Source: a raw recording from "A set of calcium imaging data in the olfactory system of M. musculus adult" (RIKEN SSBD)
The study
In vivo two-photon GCaMP imaging of sensory neuron cell bodies, their axon terminals in olfactory bulb glomeruli, and mitral/tufted (M/T) cells, comparing activity during nasal airflow and during odors at several dilutions.

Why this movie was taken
It is one trial of a concentration series with octylamine, 'Pna' (probably phenethylamine) and blanks, in a tracheotomized living mouse. The signal is GCaMP3 (brighter when calcium rises) in olfactory bulb M/T cells, inferred to be dendrites in glomeruli. Odor: octylamine 1:900, read from the file label. Artificial sniffing, one cycle per 0.6 s (inferred). Stimulus times were not recorded; onset at about 55 s is inferred from sampled trials of the series, and offset is unknown. Both panels show the same 509 x 24 µm strip, 0.66 µm per pixel. Top: gray fluorescence, lightly smoothed. Bottom: dF/F against the mean of 48-53 s, with 4 µm blur: black no change, red +30%, yellow +80%, white +150% or more, blue -25%, cyan -50%. 207 frames, 0.106 s apart, each the mean of 3 scans, from 48.0 to 69.8 s of a 73 s recording. No motion or bleaching correction; detector offset not subtracted.

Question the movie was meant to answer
Does M/T fluorescence along the strip change around the inferred odor time or with the sniff cycle and, if so, where, when and in which direction?

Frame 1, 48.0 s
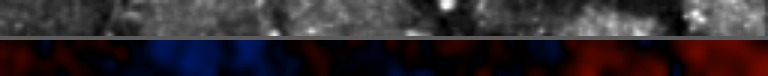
This strip crosses the glomerular layer of a living mouse's olfactory bulb, where mitral and tufted cells spread their apical dendritic tufts. In mice, each glomerulus gathers axons from sensory neurons expressing one odorant receptor; their glutamate excites the tufts, while periglomerular and other interneurons hold them back. GCaMP3 brightens as calcium enters active dendrites, so it reports depolarization and spiking with a lag, and inhibition only where it lowers ongoing calcium. The granular bright patches, tens of micrometres wide, are probably dendritic neuropil of separate glomeruli; the dark gaps may be vessels or unlabelled tissue, and the small, very bright spot may be a labelled cell body or process.

Because the mouse is tracheotomized, nasal airflow can be driven independently of breathing. The trial asks whether octylamine, expected near 55 s, excites or suppresses particular glomeruli beyond any activity driven by airflow alone.

At 48.0 s, before the inferred odor, the dendrites are not uniformly quiet: two neighbouring patches toward one end sit modestly above their 48–53 s mean, while one nearer the opposite end sits below it. Glomeruli may be at different points of sniff-linked or spontaneous activity, but one frame cannot separate this from noise or slight tissue movement.

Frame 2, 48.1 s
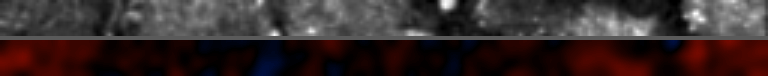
The low-calcium patch near one end has come back to its average within a single 0.1 s step, so its earlier dip was not sustained inhibition. The dip spanned roughly 80 µm, about the scale of one glomerulus, and its granular dendritic neuropil brightens slightly as it disappears. The extreme end beyond it also rises a little, while the two patches at the opposite end stay modestly raised.

One possibility is that airflow-driven receptor input is starting to depolarize M/T tufts in this glomerulus, since one step is about a sixth of the inferred 0.6 s cycle. GCaMP3 can begin to rise this quickly, although it decays more slowly. Photon noise or a small focus shift could produce the same change. A narrow low spot remains beside a dark gap, where slight movement matters most. Only repetition at the sniff period would support airflow; octylamine is not expected for another 7 s.

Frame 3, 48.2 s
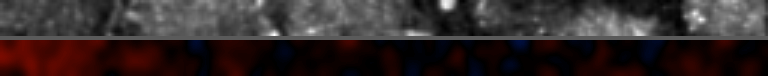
The two ends of the strip now move in opposite directions. At the end that had begun to rise, M/T dendrites gain a little more calcium signal across roughly 60–70 µm, about one glomerulus wide, making this a rise over two successive steps. At the opposite end, the two patches that had stayed modestly raised fall back almost to their average.

Airflow could produce this if receptor input and local inhibition reach different glomeruli at different phases of the cycle; in other work, M/T cells do lock to different sniff phases. That remains a guess, because less than half of one inferred cycle has passed. The fall is also suspiciously quick for GCaMP3, which usually takes a few tenths of a second to decay, so noise or slight focus movement probably contributes. The low spot beside the dark gap has mostly faded too, arguing against sustained inhibition there. Octylamine is not yet expected, so these small changes more likely reflect baseline fluctuation than odor coding.

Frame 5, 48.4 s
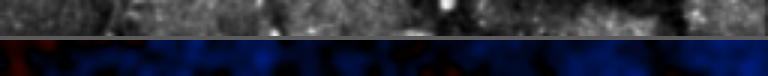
Calcium is now falling in M/T dendrites along most of the strip. The two patches at the far end, raised at 48.0 s, drop below average first. The glomeruli between follow by 48.4 s, while the end that had been rising falls last, to near its average. The opposite directions noted at 48.2 s are therefore better read as one decline that reaches the ends at different times.

Such a broad fall, lasting two or three steps, is unlikely to be photon noise alone. It would fit a pause in airflow-driven receptor input as GCaMP3 decays: the far patches went from high to low in about 0.35 s, near half the inferred cycle. Local inhibition could add to it, but "below average" here needs only the trough of an oscillation. The neuropil texture stays in place, arguing against a large sideways shift but not a small focus change, which could also dim many glomeruli together. A recovery within about 0.3 s would favour the sniff cycle.

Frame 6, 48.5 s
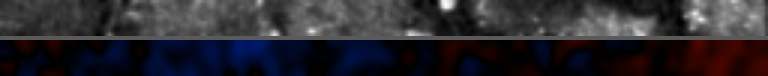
M/T dendrites in the two far patches regain calcium first. Within one 0.1 s step they go from below average to modestly above it, most strongly in the endmost glomerulus, where the granular neuropil visibly brightens. The glomeruli between the ends remain below average, some 150–200 µm from the opposite end most clearly, and that end hovers near its mean. The patches that fell first are thus the first to recover.

High at 48.0 s, low by 48.4 s and high again at 48.5 s fits roughly one 0.6 s sniff cycle, so renewed airflow-driven receptor input is probably depolarizing these tufts, with other glomeruli lagging. A fast GCaMP3 rise is plausible. This recovery meets the earlier test and weakens the idea of a single uniform focus change, though pulsation or ventilation tilting the tissue could also move the ends out of step. One cycle cannot establish rhythm, and octylamine is still not expected.

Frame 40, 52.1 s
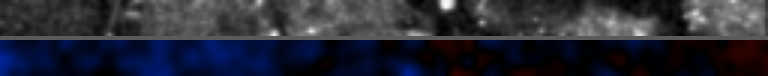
M/T dendrites are still cycling around the same baseline rather than moving to a new state. The two far patches start the latest cycle above average at 51.6 s. Nearly the whole strip is modestly raised by 51.7 s, the far patches dip first at 51.8 s, and calcium is broadly low by 51.9–52.0 s. By 52.1 s the endmost far glomerulus is again the first to recover, while the opposite end stays low.

This is the order seen at 48.4–48.5 s, at nearly the same phase six 0.6 s periods later. It strengthens the case for a rhythm locked to airflow, with far glomeruli leading by about 0.1–0.2 s. Receptor drive and local inhibition probably differ in timing between glomeruli. However, the far patches' drop within 0.2 s is fast for GCaMP3, so breathing-linked tissue tilt could contribute. No glomerulus shows a sustained gain or loss, as expected before octylamine.

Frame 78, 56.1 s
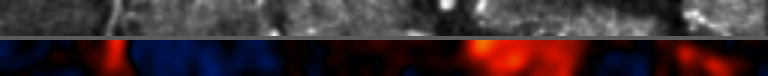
M/T dendrites in a few places leave the baseline rhythm and hold raised calcium, probably because octylamine now drives their receptor input. The rise starts abruptly at 55.1 s, in an area about 70 µm wide just inward of the two far patches and in an oblique process within the endmost far glomerulus. A thin process near the opposite end follows about 0.2 s later. The area averages about 25% above baseline, and a bright process or cell body at its edge peaks near 80% at 55.8–55.9 s. Odor and airflow seem to combine: the area's calcium swells to about 33% and falls to 16–25% with each sniff, without returning to baseline.

The two processes are probably dendrites of cells tied to activated glomeruli, perhaps outside this strip. Central neuropil begins to add small rises of about 10% at its sniff peaks. Elsewhere the neuropil still cycles around its average with troughs only slightly deeper than at 52.1 s, so lasting inhibition is not evident.

This sparse, sustained pattern argues against tissue tilt. In a blank trial of the series none of these sites rises at this time, which supports the odor as the cause.

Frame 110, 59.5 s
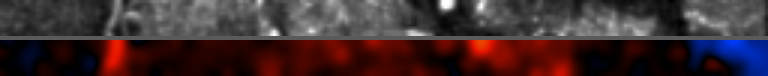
M/T dendrites in the endmost far glomerulus are now suppressed, while excitation elsewhere weakens. The far glomerulus sinks progressively from about 56.7 s, and its neuropil stays about 12–21% below baseline through the entire 59.0–59.5 s sniff cycle, so this is not the trough of its rhythm. Its sniff swing also shrinks to about a third of its pre-odor size; in a blank trial the same glomerulus keeps its full rhythm and stays within a few percent of baseline. Octylamine therefore probably removes its airflow-driven activity. Local interneurons could do this, but so could weaker receptor input: in other work, suppressed M/T calcium nearly always came with reduced glutamate input [PMC8059884]. Part of the oblique process still rises above baseline in each sniff, which argues against a simple focus loss and suggests a differently driven cell.

The strongly activated area has fallen to about 9–19%, while still pulsing with each sniff, possibly through receptor adaptation or growing inhibition. Roughly 120 µm of central neuropil, which began small sniff-locked rises soon after onset, now averages about 8% above baseline with peaks of 10–16%. The thin process near the opposite end remains active. The broad glomerulus beside it only cycles near its average, although in the blank trial it is clearly excited at this time. Octylamine may therefore be holding that glomerulus back.

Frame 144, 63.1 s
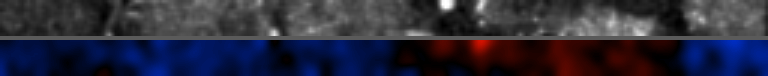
Odor drive appears to end at about 61 s, and each group of M/T dendrites responds differently. The broad glomerulus next to the thin process, flat during the odor, bursts for one sniff: it rises at 61.1 s, peaks about 23% above baseline at 61.4 s and is back near baseline by 61.7–61.8 s. Central neuropil loses its sniff pulses as the burst begins, and the thin process falls to baseline by 61.8 s. The bright patch beside the endmost glomerulus then swells to about 18% at 61.8–61.9 s. Such opposite, closely timed changes across separate glomeruli fit odor offset. The burst may be release from suppression by octylamine, whether at the receptors, where antagonism between odors is common [PMC7335155], or through interneurons.

By 62.6–63.1 s the neuropil on the opposite half, over some 260 µm, lies mostly about 5–12% below baseline. Loss of drive, adaptation or lingering inhibition could explain this shallow decline.

Airflow input evidently continues: the formerly strongest area and the bright patch beside it dip to baseline at 62.7–62.8 s, then rise again by 62.9 s. The endmost glomerulus recovers only partly from its suppression, and its oblique process keeps only a brief trace. Uniform bleaching would not spare some areas, and lateral shift stays below half a micrometre, but slow focus drift could contribute.

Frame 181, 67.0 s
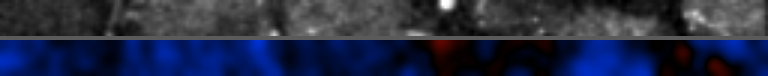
Excitation has largely ended in these M/T dendrites, but glomeruli are leaving the response differently. The formerly strongest area fades gradually and reaches near baseline by about 64.5 s. The bright patch beside the endmost far glomerulus, raised after the odor, swings the other way: it drops below baseline from about 63.3 s and stays about 8–15% below it across some 50 µm through a full cycle. In a blank trial this patch sits only about 4% low at this time, so lingering inhibition, reduced spontaneous firing or adapted receptor input after odor probably adds to any slow drift.

The endmost glomerulus moves in the opposite direction. Its peaks return to baseline at 66.5–66.7 s and its troughs fall 8–15% below, so airflow-driven activity is returning although its mean is still about 7% low. A similar low mean occurs in the blank trial, so what remains need not be odor-evoked. Its oblique process again rises above baseline, dips with the cycle and recovers by 67.0 s, so its weakness at 63.1 s was not a permanent loss of drive.

Toward the opposite end calcium stays low, most steadily by about 6–13% over some 100 µm. A similar decline follows in the blank trial, so it does not by itself show inhibition by octylamine. Opposite changes in adjacent glomeruli argue against uniform bleaching, though focus drift could contribute.

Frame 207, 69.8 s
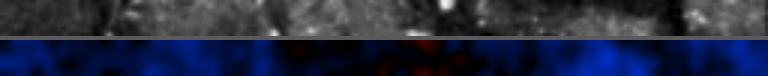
M/T dendrites are settling back into the airflow rhythm, but some glomeruli have not regained their pre-odor calcium. The endmost far glomerulus swings from about 15% below baseline at 69.4 s to near baseline at 69.6 s, then falls to about 12% below by 69.8 s. Its oblique process rises and falls with it, so octylamine-linked drive has probably faded while airflow input continues. The central neuropil peaks slightly later, at about 69.7 s, preserving the far-end lead seen before odor.

The low calcium has receded from roughly the central 100 µm but remains, at about 5–10% below baseline, across about 185 µm toward the opposite end. That shift and the endmost glomerulus's lower mean resemble those in a blank trial at this time, so they are more likely slow drift or a general after-effect of the airflow or stimulus than octylamine inhibition. The bright patch beside the endmost glomerulus is different: it averages about 11% low, against about 4% in the blank, and becomes less so at 69.6 s. Lingering inhibition or reduced spontaneous firing may hold its average down without silencing the rhythm. Uneven recovery argues against uniform bleaching alone, but focus drift remains a possible contributor.

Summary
In the olfactory bulb, receptor axons excite mitral/tufted (M/T) tufts within glomeruli while local interneurons restrain them; GCaMP3 reports the resulting calcium. Before odor, from 48 to 55 s, M/T dendrites cycled around a baseline every 0.60 s, with the far patches leading the opposite end by about 0.1 s. At 55.1 s calcium jumped in an area about 70 µm wide, an oblique process in the endmost far glomerulus and, slightly later, a thin process near the opposite end. The area averaged about 25% above baseline in its first second, then declined to about 13% by 61 s while pulsing with each sniff, so odor drive probably rode on airflow rather than replacing it. Meanwhile the endmost glomerulus sank 15–20% below baseline and lost most of its sniff swing. Near 61 s the odor probably ended: a broad glomerulus beside the thin process burst once (61.1–61.6 s), the thin process and central neuropil lost their drive, and the bright far patch rose. The active area reached baseline by about 64.5 s. At 69.8 s the centre was near baseline, while the bright patch, the endmost glomerulus and the opposite end remained modestly low.

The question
Mostly answered. Fluorescence rises abruptly at 55.1 s in the places named above, and these stay near baseline or rise only a few percent in a blank trial. At 1:100 octylamine the same area and processes rise again, so the odor is their likely cause. The decrease in the endmost glomerulus at 57–61 s is absent from the blank, but also from the 1:100 trial. Late decreases of 5–10% toward the opposite end and in the endmost glomerulus also occur in the blank, so they are not evidence of octylamine inhibition; the bright patch's late drop is deeper than in the blank. Sniff modulation is strong before odor, about ±8% in the endmost glomerulus, and odor changes it locally: it roughly doubles in the active area and shrinks to a third in the endmost glomerulus. Stimulus times are not recorded and only one blank was compared. That blank was not silent: it excited the broad glomerulus from about 56 to 62 s, perhaps through a flow change or residual odor. Lateral movement stayed below half a micrometre with no clear sniff-period component, but focus changes cannot be excluded.

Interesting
1. The endmost glomerulus was suppressed at 1:900 but not at 1:100, although its neighbours responded at both. Inhibition may win when its own input is weak and be offset by direct drive at higher concentration; M/T glomeruli that switch from suppression to excitation with concentration are described elsewhere [PMC11908152]. Reduced glutamate input is an alternative, since it nearly always accompanies M/T suppression in other work [PMC8059884]. Confidence is high for the decrease in this trial, low for the mechanism. Imaging glutamate and M/T calcium together across repeated dilutions would separate these.

2. The broad glomerulus beside the thin process was excited in the blank and in both phenethylamine trials, but not during octylamine, and burst as octylamine probably ended; no burst followed 1:100. Octylamine may antagonize its receptor, or recruit inhibition that outlasts a strong pulse. Confidence is high for the pattern, low for the cause. Imaging its receptor terminals, and mixing octylamine with a known activator, would test it.

3. Far glomeruli led the opposite end by about 0.1 s before odor, after odor and in the blank. Glomeruli may differ in airflow sensitivity or inhibitory timing; receptor and M/T calcium lock to sniffing in other work [PMC7378796]. Confidence is high for the lag, moderate for a neural cause, because focus tilt could mimic it. Changing sniff period, stopping airflow and imaging a calcium-insensitive label would test it.

